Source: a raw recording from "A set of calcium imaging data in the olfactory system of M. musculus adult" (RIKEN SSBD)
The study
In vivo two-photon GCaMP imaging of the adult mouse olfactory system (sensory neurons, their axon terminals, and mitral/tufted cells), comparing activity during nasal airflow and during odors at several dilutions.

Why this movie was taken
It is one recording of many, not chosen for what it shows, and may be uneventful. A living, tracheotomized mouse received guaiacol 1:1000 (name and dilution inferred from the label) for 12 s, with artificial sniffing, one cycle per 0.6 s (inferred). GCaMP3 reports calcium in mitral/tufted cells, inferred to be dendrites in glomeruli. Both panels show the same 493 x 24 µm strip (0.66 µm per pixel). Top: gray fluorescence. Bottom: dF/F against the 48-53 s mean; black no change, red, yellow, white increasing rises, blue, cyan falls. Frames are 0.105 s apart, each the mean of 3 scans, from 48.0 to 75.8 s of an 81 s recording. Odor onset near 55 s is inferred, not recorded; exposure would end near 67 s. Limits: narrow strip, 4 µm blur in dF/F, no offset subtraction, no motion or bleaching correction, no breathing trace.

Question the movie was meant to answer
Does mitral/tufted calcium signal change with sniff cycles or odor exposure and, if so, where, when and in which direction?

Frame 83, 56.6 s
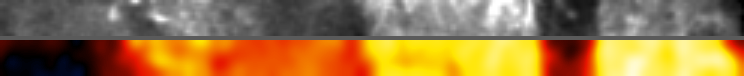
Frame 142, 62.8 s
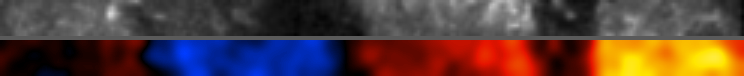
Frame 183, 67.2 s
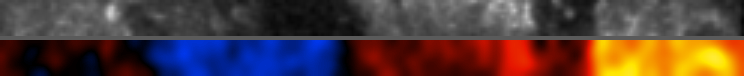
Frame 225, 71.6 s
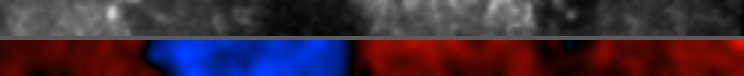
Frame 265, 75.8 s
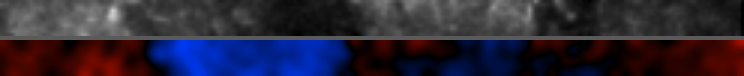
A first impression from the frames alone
An adapted glomerulus is driven again at odor offset, in sniff-sized bursts. Seen: late in the odor the bright group's sniff peaks are about 14-18%. As the far-end group drops from about 69% to 31% (67.4-67.9 s), those peaks grow to about 50% at 68.4-69.0 s and are still about 45% at 70.2 s, with low troughs between. The notes report it in two of three other trials. Inference: release from lateral inhibition, recovery from a sensory conduction block as the dose falls, or nonmonotonic dose tuning could each do this. Sniff-locked bursts favour renewed sensory input over an intrinsic rebound, which would not need each inhalation.

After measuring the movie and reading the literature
One glomerulus responds again when odor ends
In three of four recordings from one spot in one mouse's smell centre, a patch whose reaction had faded during about 12 seconds of odor brightened again for about 4 seconds when the odor appeared to stop, peaking with each sniff; the cause was not tested.

The cause of this event cannot be tested with these files: there is no odor or flow sensor, no sensory-terminal imaging, no dose series and no clean-air control. What can be shown is the event itself, in 3 of 4 trials from one field of view.

In those trials the central glomerular group is strongly excited when guaiacol arrives, fades over about ten seconds, and rises again when the far-end group falls. In the main movie sniff peaks go from 17-26% to 47-52% for four sniffs and return to the late-odor level by about 5 s. Measured as whole-cycle means the step is +19, +20 and +17 points; the same measure never exceeds about +2 before odor, and only falls elsewhere late in the odor. The raw panel shows it, the gap between groups does not rise, lateral shifts are tiny and saturation is absent. Blur, averaging and scaling could not create it; axial motion was not measured. "Low troughs between" needs softening, since troughs rise too.

Trial 21 shows no rise (31 to 23%), although its far-end group also collapses. That speaks against simple release from this neighbour, but not conclusively: the far-end group was less active there during odor, and a small rebound could hide in a falling trend. Trial 21 had lower central and far-end responses and a smaller far-end tail, which suggests less exposure; yet its left group responded more strongly and longer, and central fading took the same time. Dose, trial order and state are confounded, with n=1.

My preferred inference, at about 45%, is that sensory neurons feeding the central group were desensitized or blocked by the odor and became drivable again as it thinned. Recovery from bulbar inhibition or from unseen glomeruli is about 25%, the far-end neighbour about 13%. Several facts fit none of these neatly: the left group sinks further at offset in all four trials, the far-left strip rises in all four, and the far-end sniff phase jumps. The central group's near-constant phase is also that of plain airflow, so it cannot show odor drive, and sniff locking does not rule out an excitable cell paced by airflow.

The first reader's pixels are right; the preference for renewed sensory input is reasonable but untested. OFF responses in mouse juxtaglomerular cells are the nearest result I opened; adaptation, overload silencing in mutants and moth receptor rebound are known. What remains is a sniff-resolved second response in the same mitral/tufted glomerular signal. The likely source paper and the 2013 afterimage paper were not readable. Decisive tests: step down the dose with an odor sensor while imaging sensory terminals, and switch clean air alone.

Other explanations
1. Recovery within bulbar circuits, or release from glomeruli outside the strip (about 25%). For: left group stays below baseline 5-8 s after offset; far-left strip rises at offset in 4 of 4. Against: nothing decisive; these movies cannot separate it from the best explanation.
2. Release from lateral inhibition by the visible far-end group (about 13%). For: timing in 3 of 3 rebound trials; the far-end group is less active during odor in 21 (66 vs 75-78%). Against: in 21 the far-end falls abruptly (about 49 to 10%) with no rise; the two groups decline together during odor (r=0.91-0.96), though parallel decay is weak evidence and a small masked rebound in 21 is possible.
3. Intrinsic mitral/tufted rebound (about 7%). For: troughs and mean rise. Against: whole-group mean was above baseline before offset and the rise lasts about 4 s. Sniff locking does not exclude it, since airflow input could pace an excitable cell.
4. Valve, pressure or flow change, or a second odor pulse (about 6%). Against: smooth far-end fall; 21, presumably the same protocol, lacks it. No sensor.
5. Motion, focus or display artefact (about 4%). Against: gap, lateral registration and raw panel. Axial motion not measured; far-left rise unexplained.
6. Habituation across trials as the reason 21 differs: untested; compatible with any of the above.

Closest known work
Nearest opened: PMC3578271, two-photon imaging of mouse juxtaglomerular neurons, some with OFF responses timed to odor offset, confirmed by varying duration. Same: offset calcium rise in the glomerular layer. Differs: separate OFF cells. What is left as new: the same M/T glomerular signal excited, faded, then excited again with sniff resolution.
PMC4585128 (opened): 30 s odor reduces later glomerular responses, attributed to peripheral adaptation; no offset increase in the passages read.
PMC7198493 (opened): OMP-knockout olfactory neurons silenced by sustained depolarization; wild-type-like heterozygous neurons instead adapted to a moderate level, which goes against block in a normal mouse.
PMC11449909 (opened): moth receptor neurons show onset burst, offset inhibition, weak rebound; it cites depolarization block in Drosophila (Tadres 2022, PMC9757753, not available). Differs: insect, silent phase first.
PMC4672005 (opened): M/T adaptation resembles dilution; no offset rebound in passages read.
PMC8127944 (opened): includes 1 s after the plume, citing inhibition-induced tufted-cell rebound (Cavarretta 2018); supports rival 3.
PMC6367436 (opened): lateral inhibition mostly sparse or weak.
PMC8578712, PMC8369031, PMC5179112, PMC4219419, PMC12236928: opened by keyword, no such result found.
Not available: PMC3761593 (Patterson 2013, odor afterimage in the bulb), probably the closest precedent.

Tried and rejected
Lateral motion as cause: not supported. Sniff phase as a test of odor versus airflow drive: uninformative. Spontaneous far-end bumps before odor as a test of lateral inhibition: correlations -0.2, 0.49, 0.72, 0.21, inconsistent and contaminated by sniff modulation, no weight. My earlier reading of 21 as plainly a weaker dose: weakened by its stronger left-group response and equal central fading time. My earlier reading that glomeruli recover in order of affinity: dropped, two groups and no affinity measure. First automatic onset detection tripped on baseline bumps; discarded. One search refused at the limit.

